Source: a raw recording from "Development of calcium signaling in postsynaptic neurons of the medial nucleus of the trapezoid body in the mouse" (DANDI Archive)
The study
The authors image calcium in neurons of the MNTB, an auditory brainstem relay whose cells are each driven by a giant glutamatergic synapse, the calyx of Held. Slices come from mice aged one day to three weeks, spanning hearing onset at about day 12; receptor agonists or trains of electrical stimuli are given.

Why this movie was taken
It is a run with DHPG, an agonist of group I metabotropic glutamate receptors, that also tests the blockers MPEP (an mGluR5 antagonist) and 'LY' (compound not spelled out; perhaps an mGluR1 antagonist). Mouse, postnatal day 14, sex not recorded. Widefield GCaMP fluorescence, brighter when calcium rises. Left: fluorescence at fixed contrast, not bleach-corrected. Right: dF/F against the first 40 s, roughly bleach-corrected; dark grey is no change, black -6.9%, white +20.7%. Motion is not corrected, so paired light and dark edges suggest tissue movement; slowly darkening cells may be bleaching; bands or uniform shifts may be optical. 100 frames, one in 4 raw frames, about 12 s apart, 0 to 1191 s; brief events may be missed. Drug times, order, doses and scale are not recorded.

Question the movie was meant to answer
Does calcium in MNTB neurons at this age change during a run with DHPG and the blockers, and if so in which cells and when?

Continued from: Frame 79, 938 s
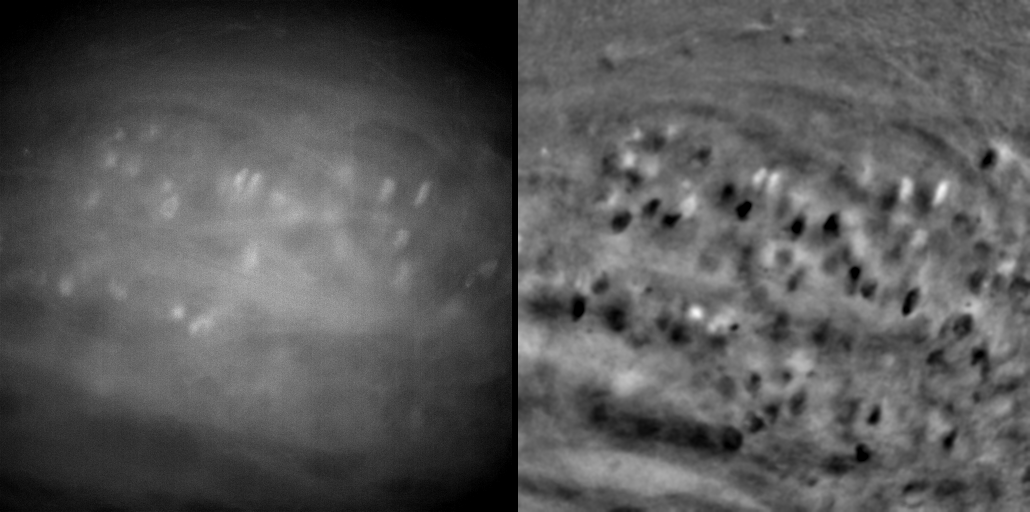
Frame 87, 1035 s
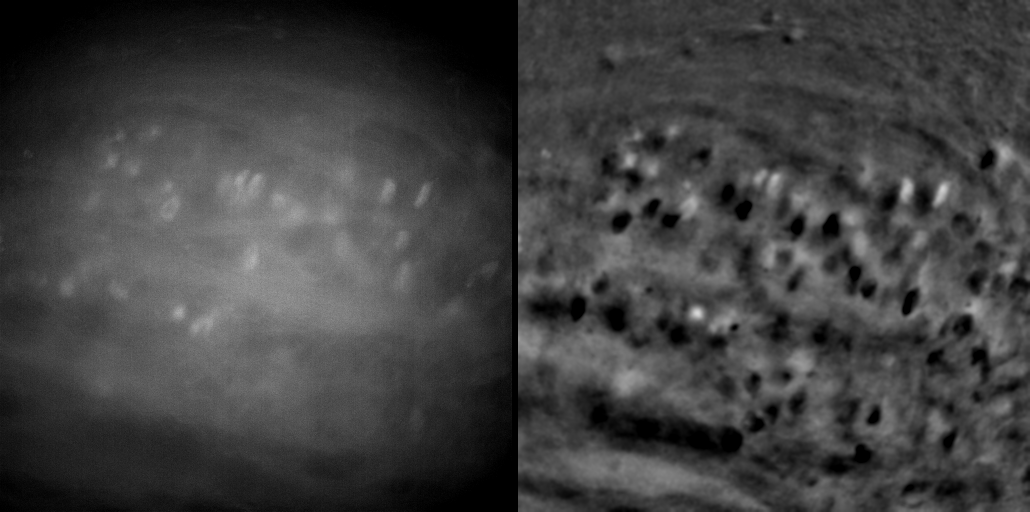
The principal neurons still show no calcium rise, alone or together, from 938 to 1035 s. The nucleus fades smoothly by about 5%, cells and intervening tissue together, as bleaching or a slow loss of light would do. The dark patches in the lower-left row deepen with it by about 999 s; they mark where somata lay during the baseline, so a fall in calcium need not be involved. A round soma in the upper left of the nucleus shows a steady bright rim around a dim centre in raw fluorescence. That rim is probably GCaMP in cytoplasm around a nucleus that excludes it; it did not change over this interval.

Between 1023 and 1035 s the bands above and below the middle, with the border stripe below the lower-left neurons, darken sharply, while the middle of the nucleus loses less than 1%. The lower-left soma keeps its contrast with its surroundings. This is the banded flicker again, so it is no evidence of MPEP or LY acting, and no DHPG response has appeared for them to block.

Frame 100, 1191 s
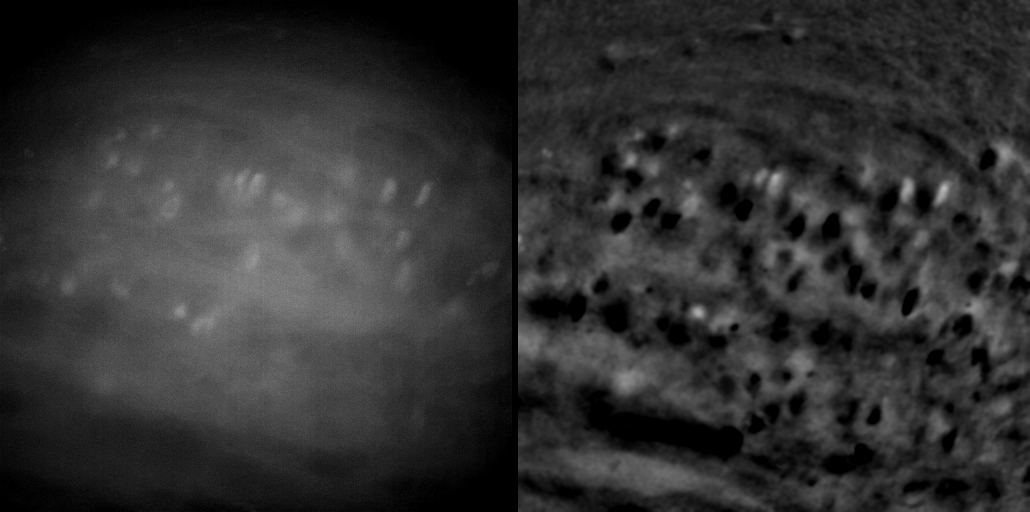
The principal neurons end the run with no calcium rise that stands apart from focus or movement. From 1035 to 1191 s the nucleus fades smoothly by another 5%, and the somata in focus, the lower-left one included, gradually lose roughly a tenth of their contrast, without the peak or decay expected of a store-release transient. Bleaching or slight defocus shared by all of them explains this best; a small fall in calcium cannot be excluded.

At 1167 s the bands above and below the middle lighten, then by 1191 s they darken sharply, the border stripe below the lower-left neurons with them, while the middle of the nucleus loses under 2%. This is the banded flicker once more, so the final darkening is not late blockade by MPEP or LY.

Over twenty minutes, no group I mGluR response to DHPG could be identified in any neuron. That does not show the pathway is lost at P14: a blocker may have been present throughout, and small or brief rises could be hidden by drift and 12 s sampling. The lower-left soma's long plateau remains ambiguous, though focus explains it best.

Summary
MNTB principal neurons receive fast glutamatergic drive from the calyx of Held; group I mGluRs could add slower calcium signals through Gq, IP3 and store release. At 0 s dozens of somata carry GCaMP at uneven brightness. The slice then drifts sideways and through focus, giving the somata paired light and dark edges. By 746 s many neurons seen at baseline have left focus and others have entered it, so black dF/F patches mostly mark where baseline somata used to lie. One lower-left soma gained contrast with its surroundings until roughly 600 s while its section in focus shrank, lost about a third of that contrast by 806 to 830 s with its neighbours, partly regained it by 914 s, then faded after 1035 s. The whole nucleus, cells and intervening tissue together, brightened twice: by about 5% from 132 s to a peak near 290 s, and by about 8% from 758 to 902 s, ending in a 7% drop in one step by 914 s that did not reverse. Separately, straight-edged bands above and below the middle flickered throughout; that is an imaging effect. Raw fluorescence fell overall, consistent with bleaching. I identified no somatic calcium transient or oscillation.

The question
The movie does not answer it. No neuron shows a calcium change that can be assigned to DHPG, and without a response MPEP and LY cannot be judged. With movement followed, no soma departed briefly from its slow trend by more than about 2% of local brightness; in another P14 DHPG recording the same comparison reveals a soma gaining about 11%. The two whole-nucleus brightenings are the only candidates for a population response. Another run from the same animal brightens and dims at nearly the same times, so they probably follow the protocol, perhaps solution changes. Both slices lose sharpness as they brighten and the second episode ends with a quick drop and sharper cells, so an optical or bath effect is likelier than calcium; a diffuse neuropil or glial signal remains possible. The cells in focus at the end are largely not those used for the baseline, so late dF/F does not follow single neurons. Brief events could fall between samples, drug times are unknown, and blockers may have been present throughout.

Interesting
First, the lower-left soma stays bright for more than ten minutes. Sustained calcium entry or stress is possible, but I have low confidence; focus is likelier. Volumetric imaging with a calcium-insensitive red marker, then removal of external calcium, would separate these.

Second, the two shared brightenings could hide a diffuse response, since astrocytes strongly express mGluR5 in early postnatal brain [PMC8952801] and mGluR5 is reported on both sides of MNTB synapses [PMC13648617]. My confidence in calcium is low. A vehicle exchange on the same schedule, with a reference fluorophore, would test it.

Third, somata differ in brightness at 0 s, and by 746 s one upper-left soma has a bright rim around a dim centre. The rim probably reflects GCaMP excluded from the nucleus (moderate confidence). The brightness differences could reflect expression, depth or resting calcium; ratiometric or lifetime imaging, with a nuclear stain, would test this. The dark stripe below the lower-left neurons is no separate structure: it is the border of dim tissue beneath the nucleus, moved over brighter baseline tissue and one former soma.

